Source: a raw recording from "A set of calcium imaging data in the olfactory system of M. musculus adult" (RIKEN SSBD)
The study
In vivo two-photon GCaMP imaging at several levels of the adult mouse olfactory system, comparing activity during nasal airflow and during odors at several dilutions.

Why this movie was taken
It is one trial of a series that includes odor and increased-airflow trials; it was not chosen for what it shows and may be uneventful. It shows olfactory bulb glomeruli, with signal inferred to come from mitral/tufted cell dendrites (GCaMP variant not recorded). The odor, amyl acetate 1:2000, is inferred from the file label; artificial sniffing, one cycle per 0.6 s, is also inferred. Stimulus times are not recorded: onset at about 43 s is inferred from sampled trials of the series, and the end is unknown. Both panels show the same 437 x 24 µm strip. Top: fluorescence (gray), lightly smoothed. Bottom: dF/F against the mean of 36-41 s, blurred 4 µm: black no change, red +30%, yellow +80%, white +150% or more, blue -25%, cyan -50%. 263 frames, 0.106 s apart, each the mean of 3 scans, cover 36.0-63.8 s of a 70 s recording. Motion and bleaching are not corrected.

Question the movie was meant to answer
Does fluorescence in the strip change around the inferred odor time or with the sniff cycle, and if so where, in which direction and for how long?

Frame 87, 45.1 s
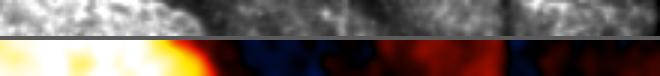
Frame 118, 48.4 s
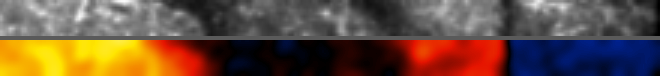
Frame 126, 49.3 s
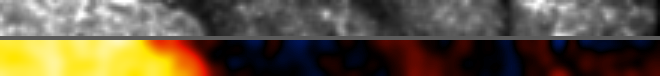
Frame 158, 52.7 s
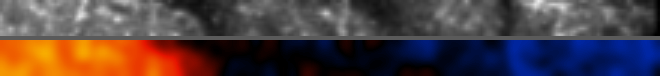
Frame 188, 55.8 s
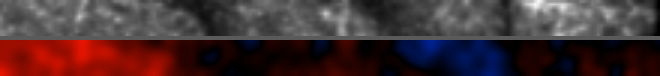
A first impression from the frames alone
Sniff modulation grows while the mean response falls, as if the tonic part adapts and the phasic part survives. From the notes, the peak-to-trough swing is about 14-17 points near 44.5-45.1 s on a level near 140%. It is about 28 points at 48-49 s and still 25-30 points at 52-55 s on a level near 60%. The mean more than halves while the absolute swing nearly doubles and then holds. Simple scaling of every volley by receptor adaptation would shrink both together. Receptors or axons may lose a sustained between-sniff component, so each inhalation becomes better resolved as the odor continues. The main alternative is partial GCaMP saturation or slower decay at high calcium, which would compress the early swings. The values come from the notes; the mechanism is inference.

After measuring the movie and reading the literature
Sniff pulses hold steady as odor response fades
In one odor-driven spot of the mouse olfactory bulb, in one trial, the average response falls by more than half over ten seconds, but the pulse added by each sniff stays about the same size instead of growing as first reported.

The tests that would settle the mechanism (weaker dilutions, another indicator, axon imaging) cannot be run here, and the only other movie gives mixed evidence. What follows rests on one glomerulus in one odor trial.

When the odor arrives, the glomerulus at the dim end of the strip brightens strongly and its average signal then sags for about ten seconds, with each artificial sniff riding on top. The first reader thought those ripples grow as the average falls. They do not.

The gray panel, with its contrast curve undone, matches the colour dF/F panel almost perfectly, and pixels that never clip give the same trace. The mean falls from 1.34 to 0.57 dF/F, so that half of the observation is right. The swing is 0.23 in the first window, 0.28 in the second and 0.25 at the end; 17 of 17 windows lie within 15% of their median, with a slight downward drift. Peak-to-interpolated-trough values and ten separate pieces of the glomerulus agree. Synthetic traces show that a doubling, or shrinkage in step with the mean, would have been detected. The small early value comes from the first dip, when the response was still turning from rising to falling. Movement and neighbouring signal do not explain the rhythm, and averaging three scans reduces all sniffs equally.

What is seen, then, is a nearly constant sniff increment on a falling pedestal. Plain proportional adaptation viewed through a linear indicator would not give this. The cause is untested. Selective loss of drive that persists between sniffs is slightly preferred (about 50%).

The serious rival (about 40%) is a compressive indicator. With a ceiling within about 1.2-1.4 times the observed peak, the same trace is consistent with every volley adapting together, and slower early decay fits either account. I applied the same curves to the airflow trial of the same glomerulus. With a low assumed floor the separation remains, against compression; with a high floor it nearly vanishes. Other results also go against a general rule: much of the late airflow swing is the pre-stimulus rhythm, and a second airflow-responsive glomerulus loses swing along with its mean.

The source paper could not be read. The nearest opened paper, PMC8059884, already describes tonic and inhalation-linked input, adaptation over repeated inhalations and reduced sniff coupling for esters at high concentration; PMC3610170 describes habituating sniff-triggered signals. What is left as new is only the flat swing in this single trial, of low interest.

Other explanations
1. Indicator compression (partial saturation, possibly with a supralinear Hill curve) with all volleys adapting together: about 40%, not excluded. For: inverting n = 2 with a ceiling of 3-3.5, or n = 1 near 3.5, makes swing proportional to mean in the odor trial. Fractional decay is at most about 1.2 per s early, about 1.6 late, about 2.0 after offset. Against: the ceiling must be within about 1.2-1.4 times the peak; with a ceiling of 6 or more the relative rise remains; the same curves do not flatten the airflow trial at low floors. It may act together with tonic adaptation.
2. The reported growth comes from treating the first, still-rising cycle as typical of the early response: about 85% for that part of the claim. Reading sparse stills may have added to it.
3. Display clipping: up to 6% of gray pixels clip and up to 55% of left-glomerulus dF/F pixels are near white early. This hampers reading by eye, but clip-free pixels give the same trace.
4. Averaging of three scans (0.106 s) attenuates a 1.66 Hz rhythm by a fixed few percent (inference), so it cannot make the swing flat. The fixed 36-41 s baseline and unsubtracted detector offset rescale mean and swing together; the offset and floor do change swing/mean. The excerpt contains onset and offset.
5. Motion or breathing artefact: under 5%.
6. Declining odor supply: possible, no stimulus record; alone it would be expected to shrink the swing too.

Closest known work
Nearest: PMC8059884 (passages opened), glutamate imaging on mitral/tufted dendrites with 2-Hz inhalation and 4-s odor. Same: tonic and inhalation-linked components, adaptation over repeated inhalations, weaker inhalation coupling at higher concentration, especially for esters. Differs: glutamate rather than calcium; in the passages read, no constant swing on a falling mean within a trial.
PMC3610170 (passages opened): GCaMP in mitral/tufted cells; responses modelled as summed sniff-triggered transients whose amplitude habituates with sniff number, clearly in awake mice and little in anesthetized ones. Differs: all components scale through one amplitude; here the swing is constant.
PMC6597857 (passages opened): artificial inhalation with GCaMP6f, but single inhalations at 0.25 Hz chosen to minimise adaptation.
PMC7378796 (passages opened): sniff-locking of GCaMP6f in axon terminals and mitral/tufted cells, mostly baseline locking.
PMC4585128 (abstract only): habituation of glomerular responses after prolonged odor; no sniff-by-sniff result in the abstract.
Left as new: only the measured flat swing over about 10 s on a halving mean, in one glomerulus.

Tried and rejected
Growth of absolute swing: rejected by two estimators, ten blocks and synthetic tests. Swing scaling with the mean: rejected for raw fluorescence only. Motion, spill-over and duplicated frames: rejected. Linear deconvolution leaves the flat swing but cannot test a nonlinear indicator. Hill inversion cancels the effect in the odor trial with a ceiling close to the peak. The same inversion on the airflow trial, added on review, depends on the unknown floor and is inconclusive. Three neighbouring regions in the odor movie have means near zero to 0.11 and cannot test it. First analysis script failed on an import and was rerun.

